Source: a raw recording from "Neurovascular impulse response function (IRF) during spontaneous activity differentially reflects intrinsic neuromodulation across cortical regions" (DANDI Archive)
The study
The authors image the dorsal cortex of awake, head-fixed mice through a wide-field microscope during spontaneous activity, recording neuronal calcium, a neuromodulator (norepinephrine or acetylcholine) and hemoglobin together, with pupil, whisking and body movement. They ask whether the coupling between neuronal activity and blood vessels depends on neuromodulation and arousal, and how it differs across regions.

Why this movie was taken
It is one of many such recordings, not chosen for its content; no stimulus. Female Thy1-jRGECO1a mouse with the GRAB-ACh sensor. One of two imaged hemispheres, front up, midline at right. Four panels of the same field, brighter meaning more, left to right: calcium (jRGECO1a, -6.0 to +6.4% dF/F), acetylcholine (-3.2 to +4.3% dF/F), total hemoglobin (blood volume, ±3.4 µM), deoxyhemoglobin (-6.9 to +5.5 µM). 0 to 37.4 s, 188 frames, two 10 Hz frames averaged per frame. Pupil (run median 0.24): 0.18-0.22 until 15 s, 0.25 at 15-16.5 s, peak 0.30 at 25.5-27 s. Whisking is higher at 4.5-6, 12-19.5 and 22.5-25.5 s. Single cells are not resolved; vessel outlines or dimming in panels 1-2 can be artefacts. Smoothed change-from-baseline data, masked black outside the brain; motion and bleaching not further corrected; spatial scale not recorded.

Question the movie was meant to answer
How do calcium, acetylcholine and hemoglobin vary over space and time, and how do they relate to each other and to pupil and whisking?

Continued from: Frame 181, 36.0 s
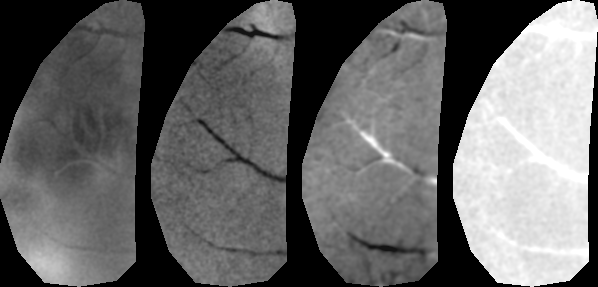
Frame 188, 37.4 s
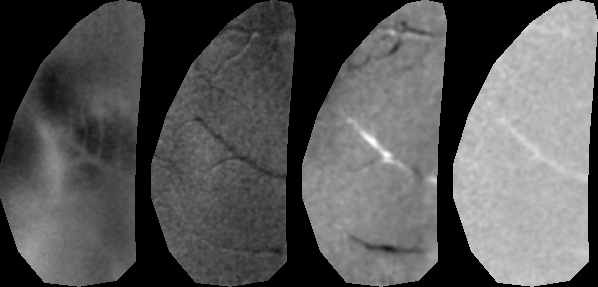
Vessels refill and wash out the deoxyhemoglobin overshoot, as they did after 27.6 s. Blood volume rises moderately across the hemisphere to about 37.0 s, then eases, while deoxyhemoglobin falls fast until 36.4 s and more slowly to 37.0 s, ending still above baseline with a slight rebound. The near-uniform timing, including over silent cortex, again favours global vasomotion over local coupling.

Excitatory neurons remain in the quiet-state pattern. The medial sensorimotor patch stays suppressed throughout, while posterolateral activity fades and a small anterolateral focus appears at 36.2-36.4 s. That focus is deeply silent by 36.8 s, and posterior cortex partly recovers at 37.0 s. By 37.4 s a narrow band, probably somatosensory, activates between the silent far-lateral and medial zones, resembling a travelling network state.

Acetylcholine loses its frontal excess by 36.2 s and stays below baseline, lowest frontally from 37.0 s. Deoxyhemoglobin is falling meanwhile, so waning release is likely, although rising blood volume may deepen the drop.

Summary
Excitatory neurons in this awake cortex switch between regional activity, brief widespread bursts and local silence, while acetylcholine and the vessels change more broadly. At low arousal, the medial sensorimotor patch falls silent again and again (0.0, 1.6, 3.4-4.4 s), at 0.0 s while lateral cortex is active. A burst at 4.6 s accompanies raised whisking, then regional activity drifts with little whisking until about 12 s. During raised whisking the sensorimotor area bursts at 14.4, 15.6 and 16.8 s, then again from 23.2 s with sustained activity to 25.6 s. Silent states return at 27.8, 29.8 and 36.0-37.4 s; posterior cortex has its own brief silences (2.0, 9.8, 10.6, 17.6, 20.8, 30.6 s).

Acetylcholine rises with most bursts, often most in frontal motor cortex, and is low between them (8.8, 28.0, 37.0 s).

Vessels respond more slowly: blood volume rises and deoxyhemoglobin falls about 0.6 s later, as oxygenated inflow washes it out (24.0-25.0, 30.0-31.2, 33.0-34.2 s). Excess deoxyhemoglobin accompanies low blood volume (8.4, 27.6, 36.0 s), then clears as vessels refill.

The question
The movie answers this partly. Spatially, calcium is strongly regional, acetylcholine broad with a frontal bias, and hemoglobin mostly shared across the hemisphere, deoxyhemoglobin almost entirely. In time, hemisphere-wide blood volume does not reliably follow hemisphere-wide calcium. Once the shared part is removed, however, regions with more calcium gain more blood about 0.8 s later (mean correlation 0.33), and a similar 1.0-1.2 s lag appears in two other recordings. The anterolateral refill at 7.6-9.0 s shows this most plainly. Local coupling therefore rides on a larger global vascular signal. In other awake mice vasomotion is episodic and patchy [PMC12361817], so such uniform changes point to arousal-linked or systemic control. Whisking is raised around the bursts at 4.6, 14.4-16.8, 23.2-25.4 and, modestly, 33.6 s. The frontal excess of acetylcholine follows whisking closely (correlation 0.78 over 1.5 s averages), and acetylcholine rises before the pupil widens, yet falls during its peak (26.0 s). Acetylcholine also follows calcium without measurable lag, even locally; covariance is expected, but a few percent of the sensor-channel light can come from jRGECO1a [PMC11177117], so its fast regional detail is less secure than its frontal bias. One run, residual hemoglobin absorption and possible movement prevent causal conclusions, including whether acetylcholine alters coupling.

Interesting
1. The medial sensorimotor patch repeatedly falls silent with a similar shape (0.0, 3.4, 27.8, 37.4 s), sometimes before a burst (22.6 to 23.2 s). This could be a local down state with rebound, an early sign of drowsiness. Recurrence is clear; mechanism is uncertain. Laminar recordings with EEG, plus silencing of thalamic input, would test it.

2. Three bursts came about 1.2 s apart (14.4-16.8 s). They could follow repeated limb movements or an intrinsic network cycle. Confidence is low: there are only three, and abrupt hemoglobin changes suggest movement contributes. Limb tracking, an activity-insensitive fluorophore control and many more bouts would separate these.

3. Deoxyhemoglobin overshoots baseline across the hemisphere at 27.6 and 36.0 s, and less at 8.4 s, as blood volume is low. The second large overshoot followed a much smaller dilation than the first, which suggests active constriction while oxygen use continues, possibly noradrenergic. The overshoots are fairly certain; their cause is not, and with smaller peaks between them (29.8, 32.6 s) they are not regularly spaced. Spectral analysis of longer runs, arteriole diameter and tissue oxygen imaging, and adrenergic blockade would test it.

